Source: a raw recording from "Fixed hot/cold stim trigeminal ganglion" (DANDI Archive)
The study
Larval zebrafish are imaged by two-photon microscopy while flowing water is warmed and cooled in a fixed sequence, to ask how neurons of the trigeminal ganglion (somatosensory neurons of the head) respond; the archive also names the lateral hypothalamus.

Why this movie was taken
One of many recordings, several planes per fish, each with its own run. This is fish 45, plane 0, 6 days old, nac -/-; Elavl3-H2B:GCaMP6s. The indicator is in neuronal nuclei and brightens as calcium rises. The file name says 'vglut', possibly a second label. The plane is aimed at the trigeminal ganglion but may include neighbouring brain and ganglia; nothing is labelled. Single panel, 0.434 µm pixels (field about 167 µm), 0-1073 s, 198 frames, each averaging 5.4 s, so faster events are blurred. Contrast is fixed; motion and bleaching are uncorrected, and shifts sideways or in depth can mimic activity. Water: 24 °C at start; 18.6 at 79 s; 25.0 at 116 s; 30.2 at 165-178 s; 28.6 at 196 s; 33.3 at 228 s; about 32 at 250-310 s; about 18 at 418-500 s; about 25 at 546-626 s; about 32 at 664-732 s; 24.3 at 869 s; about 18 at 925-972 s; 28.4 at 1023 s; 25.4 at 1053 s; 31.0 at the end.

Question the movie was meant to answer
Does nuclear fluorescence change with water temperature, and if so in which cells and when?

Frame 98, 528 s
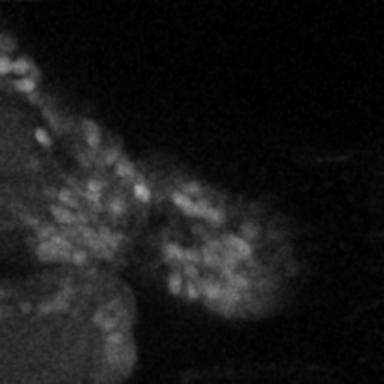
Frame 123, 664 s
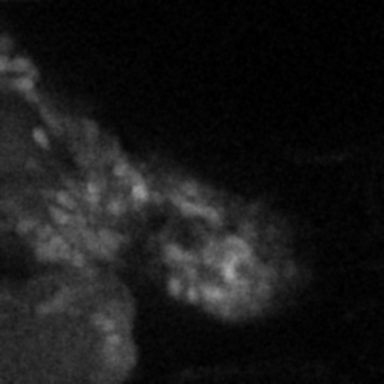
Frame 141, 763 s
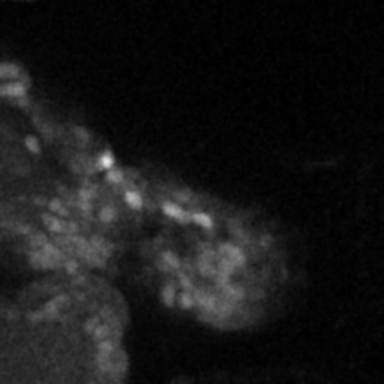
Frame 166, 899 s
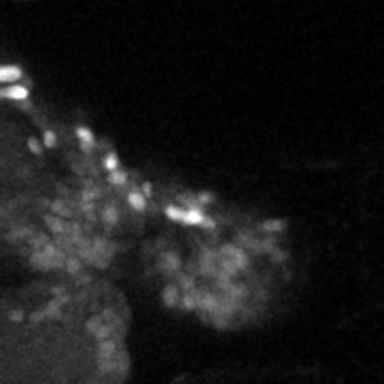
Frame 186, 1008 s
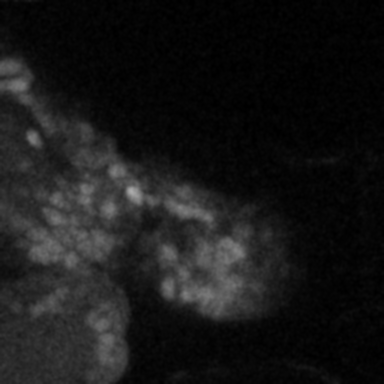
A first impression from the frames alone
The cold-sustained pair gives different signals at the same water temperature, depending on the direction of change. Seen: the pair is dim throughout 550-626 s near 25 °C, reached from cold. At 822-855 s, near 24-25 °C reached from warmth, it is clearly raised. It then jumps much higher by 899 s below 22 °C. In steady 18 °C it hardly fades. Inference: a sustained cold signal seems to sit on a reference set by recent temperature. A set point that shifts over about a minute, post-cold suppression or slow channel adaptation could do this. For a downstream reader, the pair would report cold relative to recent history. A purely absolute thermometer does not explain it. Lag between the recorded and local temperature is a weaker explanation, because each state lasted tens of seconds.

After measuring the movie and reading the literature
Same water temperature, different signal from a cold-responsive pair
In one recording of one larval zebrafish, two cold-responsive nuclei are about twice as bright at 25 °C after warm water as at 25 °C after cold water, but other recordings do not show that warmth is the reason.

Two tests that the causal claim needs could not be run: a probe beside the head, and equal 25 °C holds in a different order. A third, whether the warm-history pattern repeats, came out against: after warmth, only 18 of 85 strong cold cells in five other movies exceed their start level by a quarter.

What is seen is firm but narrow. In one movie, 2 of 2 nuclei of the edge pair are twice as bright at 25 °C reached from warmth as at 25 °C reached from cold: 0.68 against 0.34, and 0.51 against 0.27. Frame values do not overlap, a steady neighbour falls slightly, and fixed measuring boxes of three sizes agree.

Motion is an unlikely cause here. Focus just before the post-warm hold was nearly the same while the pair was much dimmer, and the pair is dim again later at the same lateral position. Slow calcium decay or slowly changing water would give the opposite sign, and a slow probe is not enough. An unrecorded local offset remains possible.

Within this movie, warmth looks like the relevant history. Cooling from the start and warming from the long cold give nearly the same curve; the two post-warm curves are shifted. Two cooling ramps of equal speed differ at 21.7-21.8 °C: 0.47 and 0.44 in the first, 0.90 and 0.69 in the third. But the third comes later as well as after warmth. A moving-reference model fits best yet gains nothing on held-out segments, and no consistent return is visible over the minute at 25 °C.

Other recordings limit the claim. There, 60 of 85 cold cells are brighter post-warm than post-cold, against 6 of 70 nonresponsive nuclei, but focus differs between the holds in all five movies. Post-warm mostly resembles the start, and start exceeds post-cold in 57 of 85, so suppression by cold or focus would fit better. In the main movie 8 of 13 cold peaks exceed their start level, which also fits a factor particular to this run.

Processing is an unlikely source: averaging 13 frames and smoothing 1.2 px act equally on minute-long holds, the contrast is fixed and its gamma was inverted, the tissue is a single plane without projection, and all but two raw frames are included. The ceiling does hide any fading at 18 °C.

The record reports no results. Relative coding of cooling is known in mouse cortex, and a moving cold set point in mouse behaviour. What is left is one fish example, its mechanism and cell identity untested.

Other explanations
1. Recording-wide change late in this movie (local water cooler than recorded, or cold sensitisation with repetition): about 25%. For: 8 of 13 cold peaks exceed their start level here, but 18 of 85 in other movies. Against: the pair is back at 0.32 and 0.23 at 28 °C (1008-1028 s), though a modest offset would survive that. Order and history are not separable in one run.

2. Post-cold suppression alone: about 7% for this pair, whose start and post-cold levels are close after guide normalisation (lower 0.32 v 0.34, upper 0.29 v 0.27). It fits the other movies better: start exceeds post-cold in 57 of 85 and post-warm resembles start. But start and post-warm are also alike in focus there.

3. Lateral or focal shift: about 8% in the main movie. The pair moves about 8 px toward the distorted left edge after 700 s. Against: frames at 680-790 s match post-warm focus at 0.965-0.970 (post-warm itself 0.973) with the lower nucleus at 0.29-0.41, and the pair is dim again later at the same lateral position. In the other five movies focus similarity between the holds is 0.53-0.70, against 0.86-0.98 within a hold, and start focus is nearer post-warm in 5 of 5, so focus may explain much of the group result.

4. Absolute thermometer with slow indicator or thermal lag at the head: about 2%. Opposite sign; the lag models predict 0.41 (lower) and 0.32 (upper).

5. Slow probe (true temperature leads the record): about 3%. A fitted lead model still gives 0.40 and 0.32.

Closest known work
Nearest opened: PMC9946826 (opened by keyword). Two-photon imaging in mouse cortex; cooling is encoded as relative change and warming as absolute level, with similar features said to be known in primate and human primary thermal afferents. Same: cold signal relative to the adapted temperature. Differs: mouse cortex, 2-s stimuli, fixed adapted temperatures.

PMC7153793 (opened by keyword): TRPM8/PIP2 review describing Brenner 2014, where mouse cold withdrawal depends on the difference from the surface the mouse stood on. Same: moving set point for cold. Differs: behaviour, mammal.

PMC4197096 (Brenner 2014): not in the open collection; known only through that review.

PMC10572325 (abstract seen, not opened): fly larval cold nociceptors burst during a fast drop. Differs: rate coding, no matched-temperature history test.

Left as new: only the case, a larval zebrafish pair in one recording. No such fish report was found.

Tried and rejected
Rigid whole-frame registration for the main movie: fails for the edge pair (a check gives 0.42 where local tracking gives 0.68), so its main-movie cell counts (median ratio 0.84 over 54 peaks, 9 above 1.2) were discarded and replaced by local tracking (9 of 13 above 1.25).

Static, calcium-lag, water-lag and lead models: none raises the post-warm hold. Moving-reference model as proof: rejected, no held-out gain.

Warm-driven reference as a general rule for cold cells: rejected, 18 of 85. Fish 97 edge cluster as a replicate: rejected as support for warm history; right nucleus 0.17 post-cold, 0.38 post-warm but 0.34 at start, left nucleus 0.36 v 0.40. Two strongest cells in fish 83: only 1.16 and 1.09.

Fading at 18 °C: at the ceiling. Focus-matched comparison in other movies: not achieved. Search limit reached.

